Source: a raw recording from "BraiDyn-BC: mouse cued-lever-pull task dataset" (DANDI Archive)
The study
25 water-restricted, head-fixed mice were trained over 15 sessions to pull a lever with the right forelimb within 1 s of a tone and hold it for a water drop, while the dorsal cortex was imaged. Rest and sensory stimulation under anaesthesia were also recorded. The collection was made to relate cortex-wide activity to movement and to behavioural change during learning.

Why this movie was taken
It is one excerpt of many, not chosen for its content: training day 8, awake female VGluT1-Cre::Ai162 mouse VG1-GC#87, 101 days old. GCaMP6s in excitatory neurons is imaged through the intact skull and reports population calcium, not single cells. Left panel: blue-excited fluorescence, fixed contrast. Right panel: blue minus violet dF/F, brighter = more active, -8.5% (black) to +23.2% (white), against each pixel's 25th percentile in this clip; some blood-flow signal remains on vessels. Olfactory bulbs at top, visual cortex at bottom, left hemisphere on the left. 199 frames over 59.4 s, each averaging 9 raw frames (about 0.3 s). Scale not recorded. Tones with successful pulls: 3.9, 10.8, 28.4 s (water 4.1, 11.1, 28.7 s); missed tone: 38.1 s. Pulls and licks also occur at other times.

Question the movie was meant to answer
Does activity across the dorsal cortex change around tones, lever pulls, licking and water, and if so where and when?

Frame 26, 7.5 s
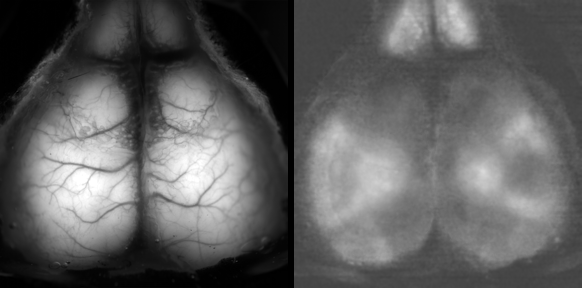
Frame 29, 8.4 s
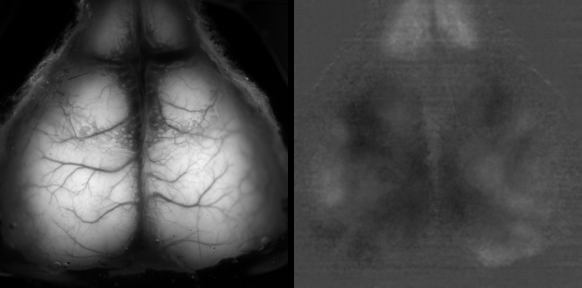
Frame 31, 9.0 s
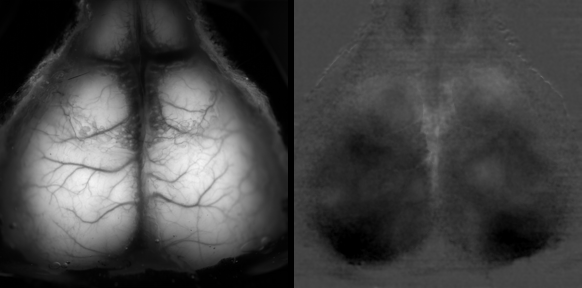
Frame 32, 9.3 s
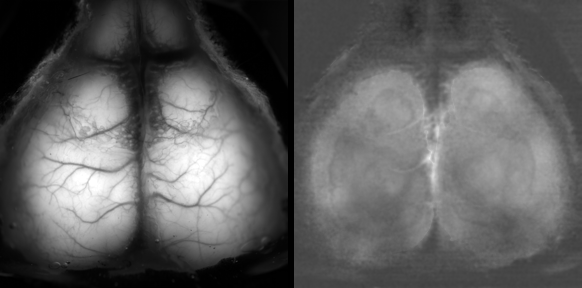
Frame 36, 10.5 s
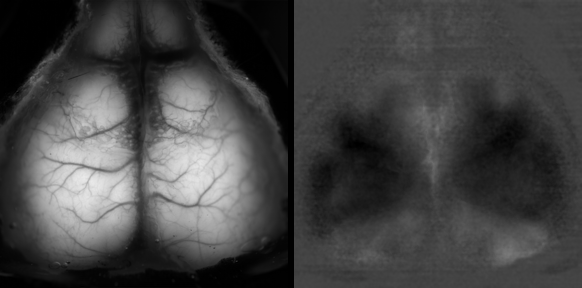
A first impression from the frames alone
The same frontal, brain-wide, body-area, collapse sequence recurs with or without tone and water. Seen: frontal activity precedes broad bursts, paired limb-trunk areas remain afterwards, then most cortex falls below baseline. This happens in rewarded trials and around self-timed licks and pulls (about 18, 23, 34, 39.6, 42.9, 53 and 58 s). Known: movement and arousal drive cortex-wide activity in mice. Inference: the task may recruit an ongoing movement-state cycle rather than create a tone-specific response. The order and the reward-independence deserve a test across sessions, especially whether training ties the cycle to the tone.

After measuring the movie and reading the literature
Frontal cortex tends to lead pull-and-lick bouts
Around bouts of lever pulling and licking, the front of this mouse's cortex usually becomes active slightly before its limb and trunk areas, but for self-timed bouts this is convincing only when six movies are pooled, and the reported final collapse is no more common than chance.

The first reader saw one repeating sequence, with or without tone and water: frontal activity, a brain-wide burst, lingering limb-trunk activity, then collapse. Two tests went against the boldest parts. In this movie the frontal lead in uncued bouts is not above chance (7 of 8, p=0.19; median p=0.31). The collapse follows 67% of bouts but also 63% of shifted controls.

What holds is narrower. Over all 12 bouts, frontal cortex reaches half its rise about 0.35 s before first lever or spout contact, and limb-trunk cortex at contact. Frontal is first in 11 of 12 (p=0.03), in 6 of 12 by at least one frame, and moving or resizing the areas does not change this. A broad burst is above chance (58% against 27%). All four steps occur in 3 of 12 bouts (p=0.11). At 15.0 s the order reverses, and the lick-only bout at 9.1 s has almost no lead.

Cued and uncued bouts are similar, not identical: limb-trunk activity is larger after cues here and on day 6, not in mouse #78. Reward or cue may add to movement.

In other movies the lead is clear on day 6 of the same mouse, mixed in three other mice and absent on day 2. Pooling uncued bouts over six movies gives 40 of 49 against 32 expected (p=0.012). Several frontal peaks have no recorded pull or lick.

Could processing make this? Motion is at most 0.1 px, and blue fluorescence alone shows the events. Averaging to 0.3 s makes short leads uncertain. The 25th-percentile baseline alone puts about a quarter of frames in the dark state called collapse. The trough is tied neither to bout end nor, convincingly, to the next bout (p=0.09). One minute of one session was sampled.

The best explanation is ordinary movement-related activity beginning in frontal motor areas (about 75%). The cause is untested: contact lags body movement in the dataset paper, and no video is supplied here. A distinct movement-state cycle is not shown.

The dataset paper partly reports this in its pull-aligned Fig. 7 text and caption. The nearest paper opened, PMC9671502, reports uncued lever pulls preceded by stereotyped motor and limb activity, with a negative phase, and oscillations enforced by repeated pulls. PMC8324299 reports motor and frontal cortex first, then most areas. Little is left as new. All 15 sessions with video-defined onsets would be needed to ask whether training changes the self-timed lead.

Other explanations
1. Frontal activity that truly precedes any movement (about 35%, can coexist with the best explanation). For: leads of 0.4-1.2 s in six bouts; ramp from about 27 s before the 28.4 s tone. Against: paws and nose start before the lever threshold; test needs video.
2. A general frontal-before-limb order of ongoing activity, not tied to bouts (about 30%). For: shifted controls give frontal first in 67%; uncued lead here p=0.31; frontal peaks without bouts. Against: all-bout p=0.03; pooled uncued p=0.004-0.012.
3. Tone- or reward-driven response as sole cause (under 10%). For: cued limb-trunk activity is larger in 2 of 3 movies tested. Against: uncued bouts also show the frontal rise and burst. A partial cue or water contribution is likely.
4. Intrinsic slow or arousal cycle gating bouts (about 15%). For: trough often shortly before the next bout. Against: that is p=0.09 here and p 0.2-1.0 elsewhere; collapse not above null; weak frontal rhythm (secondary bump 0.19).
5. Blood-flow or correction artefact: under 5% for the rise; about 20% that it changes trough depth or sustained limb signal. For: implied violet -0.7 to -0.9 at 0.6 s lag; midline vessel brightening. Against: raw blue shows the events.
6. Frame motion: under 2%, shifts at most 0.1 px.
7. Baseline choice as a sufficient account of the 'collapse': about 60% (null 63%).

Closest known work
Nearest, PMC9671502 (Mitelut et al., eLife 2022; opened): self-initiated, uncued lever pulls under widefield imaging are preceded by stereotyped multi-second changes in motor and limb cortex; repeated pulls likely enforce oscillations; isolated pulls have a single preceding negative phase. Same: uncued pulls, pre-pull activity, pull-paced oscillation. Differs: no tone-cued comparison in the passages read; decoding rather than area order.
PMC12307678 (dataset paper; opened): pull-aligned averages, see above.
PMC8324299 (opened): movement decodable from 100 ms before onset in primary motor and frontal cortex, then most regions by 25 ms. Same: frontal first, then broad. Differs: visual wheel task, shorter lead.
PMC10120783 (opened): internally and externally driven locomotion differ in activation and M2 connectivity; cautions against calling cued and uncued the same.
PMC12871110 (opened): cortical motifs precede spontaneous forepaw movement; no task.
PMC8285666 (opened): sensory-to-ALM sequence with orofacial deactivation in delayed licking.
PMC10255067: abstract only. Musall 2019: seen only as a citation.
Left as new: at most a within-task comparison of the frontal lead in cued and self-timed bouts, which here is small and only significant when pooled.

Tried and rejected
Uncued lead in this movie alone: not above shifted controls, so the earlier wording was narrowed. An earlier pooled Wilcoxon (p=0.004) tested against zero, although controls also favour frontal first; it is replaced by the shifted null. ROI placement: lead survives. Trough anchored to next onset: p=0.09 here, p 0.21-1.0 elsewhere. Collapse as a bout-end event: null 63%. Sustained limb-trunk activity explained by bout length: no correlation here or on day 2, r=0.53 p=0.08 on day 6. Left-right asymmetry for the right forelimb: frontal left/right r=0.98, limb-trunk 0.94, no consistent difference. Full cued-uncued space-time similarity: p=0.14. Isolated missed tones in other movies vary widely; not averaged. Motion and correction artefacts: a check. Not run: load, pupil or video regression (data not supplied). Checks failed on syntax or import and gave no result.

